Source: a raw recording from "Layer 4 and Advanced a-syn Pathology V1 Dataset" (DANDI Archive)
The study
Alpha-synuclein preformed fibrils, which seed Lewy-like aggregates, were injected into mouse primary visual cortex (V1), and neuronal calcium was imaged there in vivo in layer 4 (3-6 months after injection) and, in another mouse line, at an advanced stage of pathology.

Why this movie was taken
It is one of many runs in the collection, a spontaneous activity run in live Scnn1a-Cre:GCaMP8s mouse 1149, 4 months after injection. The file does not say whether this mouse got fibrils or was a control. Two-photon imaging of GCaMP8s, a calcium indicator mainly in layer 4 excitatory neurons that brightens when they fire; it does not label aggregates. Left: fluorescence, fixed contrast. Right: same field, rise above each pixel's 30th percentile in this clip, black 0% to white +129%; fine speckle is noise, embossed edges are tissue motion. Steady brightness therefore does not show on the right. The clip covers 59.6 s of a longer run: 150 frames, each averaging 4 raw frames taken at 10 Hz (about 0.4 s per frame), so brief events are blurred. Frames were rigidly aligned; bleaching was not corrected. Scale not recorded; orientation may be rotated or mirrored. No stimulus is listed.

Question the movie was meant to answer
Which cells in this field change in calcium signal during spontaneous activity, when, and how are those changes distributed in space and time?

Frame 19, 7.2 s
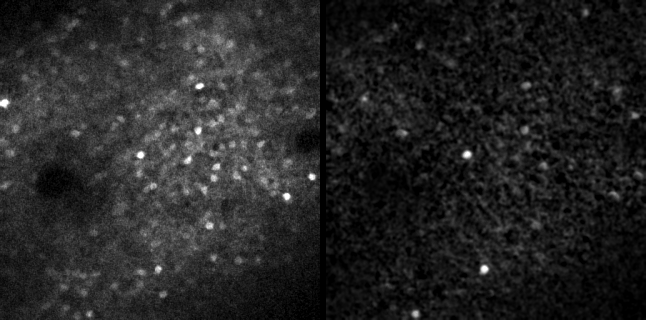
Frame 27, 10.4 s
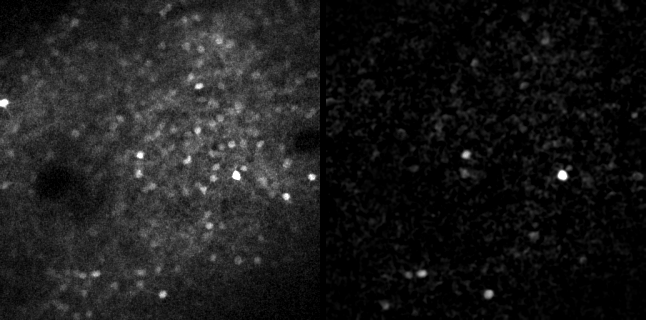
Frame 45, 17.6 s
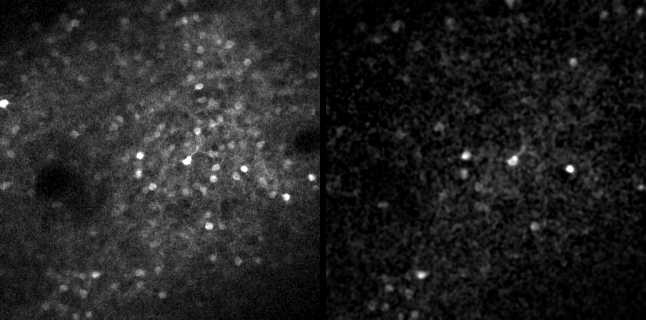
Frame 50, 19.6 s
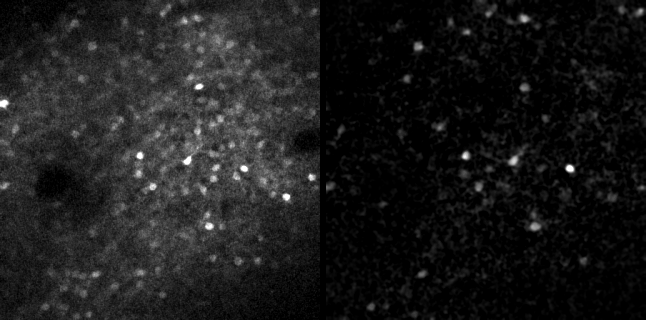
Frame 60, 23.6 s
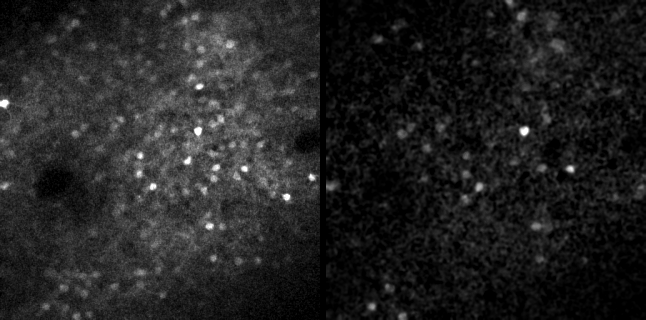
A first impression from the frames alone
Two touching neurons take turns for most of the minute. The notes describe these cells separately, but position suggests only two neurons. The small one is raised at about 1.2-6 s. The larger one takes over at 8.4-12 s. The small one then holds a long train from about 14 to 26 s. The larger one returns at 26.8, 30 and 34.4-43 s while the small one stays weak. At 25.6 s, with the small cell still active, the larger cell looks like a dark hole in the haze, so it is at or below its own baseline. Both are visible together only briefly and moderately, near 13.6 and 27.2 s. Several ordered switches between neighbours go beyond ordinary divergence. Possible causes are mutual inhibition through a shared interneuron, competing inputs, chance, or a slow axial shift that favours one of two cells lying at different depths.

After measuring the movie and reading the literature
Two neighbouring neurons alternate; no repeat found
Two side-by-side nerve cells in mouse visual cortex swapped activity about three times in one minute, but distant cells were as often opposed overall, and the one other recording that contained both cells showed no back-and-forth.

The tests that could settle this, the full 300 s run, behaviour, a depth marker and perturbation, could not be run. What is seen is one pair of neighbouring neurons in one clip with about three handovers. The small cell is active at about 1-6 s, the large one from 8.4 s, the small one from 14.4 to about 26 s, and the large one at 26.8 s and from 30 to 44 s. The changes are real: steps occur within one 0.4 s frame and the large cell's neurites fill. A dark gap separates the cells, and r is -0.50 to -0.53 whatever the neuropil weight. The dark hole at 25.6 s is a reference effect. After 44 s the large cell falls and the small one does not return.

Focus shift explains the fast steps poorly. The plane index is uncalibrated, drifts near 40 s and correlates -0.50 with the large cell, so a slow contribution remains possible.

Opposed activity as such is ordinary: 2.9% of active pairs and 7.7% of slow pairs are at least as negative. Each cell is as opposed to distant cells, and the small one rises with cells up to 186 px away. Distant-cell components account for much of the opposition with two components, less with more. Across six movies 9 of 91 neighbouring pairs and 930 of 16,706 distant pairs fall below -0.5. Permutation expects 5.3 (P = 0.08), and 6 of the 9 come from run 2 of the same mouse.

Evidence against this reading must be stated. No circular shift of the main clip matches the pair. The combination of opposed levels and opposed changes occurs in 0 of 4,155 distant pairs here, 13 of 16,696 over five movies, and 1 of 91 neighbouring pairs: this one. The thresholds came from this pair, and one such case in 91 would arise by chance about 7% of the time.

The one replication fails. A second run of the same field registers at 0.81. The large cell declines early and the small one rises weakly late, without back-and-forth: raw r -0.50, shift fraction 0.13, detrended +0.17, change-to-change -0.01. Added noise would not hide the effect, but few switches could have occurred and the plane differs slightly. This weakens the claim without disproving it.

I infer coincidence or different field-wide partners. Mutual suppression is untested. A minority of negative cortical pairs is in print (PMC11934222). No source paper was found. The excerpt is 20% of the run and could have produced the pattern. The mouse's treatment is unknown, so nothing here bears on synuclein.

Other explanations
1. Mutual suppression through a shared interneuron: about 8%. Test needed: perturbation or many switches over the full run; neither can be run here. For: the joint rarity and permutation hint above. Against: no repeat in run 2; small cell absent when the large one falls after 44 s; equally opposed distant partners.
2. Opposite coupling to running, pupil or other inputs: part of the preferred account; not testable, no behaviour stored.
3. Axial or lateral shift: about 7% as a main cause. Against: one-frame steps at frames 22, 37, 68 and 76 have no matching step in a landmark plane index, residual lateral shift is no more than 0.5 px, and inactive neighbours do not follow (r 0.04 and 0.20). For: the index correlates -0.50 with the large cell and drifts near frame 100; landmark agreement is slightly lower between the 8.4 s and 14.4 s epochs (0.964) than within the small cell's epoch (0.984). No z-stack calibrates it, so a slow contribution, such as to the small cell's drop at about 40 s, stays open.
4. Crosstalk, neuropil subtraction or display: about 2%. Against: dark gap, raw frames, same r without subtraction.
5. Averaging and excerpting: averaging 4 frames blurs timing but cannot create seconds-long opposite plateaus (inference). Excerpting can: 600 of 3000 raw frames were seen, and a short excerpt of slow traces can give a strong r by chance. Rigid alignment cannot remove axial motion.

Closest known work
Nearest opened: PMC11934222 (passages): a minority of cortical neuron pairs are negatively correlated. Differs: rat frontal spikes, mainly nonREM, no adjacency. Left as new here: only one adjacent L4 pair alternating for a minute.
PMC7604497 (passages): theory paper citing feature-specific suppression between excitatory V1 cells. Same: suppression between such cells. Differs: causal, small average effects.
PMC5911487 (passages): stimulating single L2/3 or L4 pyramidal cells in V1 reliably affects under 1% of imaged L2/3 cells; a few are suppressed. Differs: causal, L2/3 readout.
PMC8643497 (passages): fibril-seeded mice, L2/3 somatosensory cortex, higher pairwise correlation during whisking, none at rest. Differs: area, layer, direction.
PMC9512619 (passages): four fidget response types across visual layers, Scnn1a line included. Differs: no neighbour alternation.
PMC8376248 (opened): no match for anticorrelation, negative correlation or neighbour.
PMC10774145 (abstract only): ensemble stimulation in V1 suppresses cells beyond 30 µm and activates closer similarly tuned ones.

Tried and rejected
Circular shift alone: passes in the main clip but is weak evidence, as slow traces over 60 s hold few independent events and the pair was chosen by eye. Change-to-change test: passes in the main clip, fails in run 2. Power check: main-clip traces with noise added towards run-2 signal-to-noise still give -0.22 to -0.40, so noise alone does not hide it; but in run 2 the small cell is weak, the plane differs slightly, and there is hardly any switching opportunity. Same pair at 5 months (rec_16238883): registration ambiguous (0.32 against 0.25), not used. Drifting-grating run: 5 active cells, no adjacent pairs. Not possible here: full-run traces, behaviour, z-stack, perturbation.

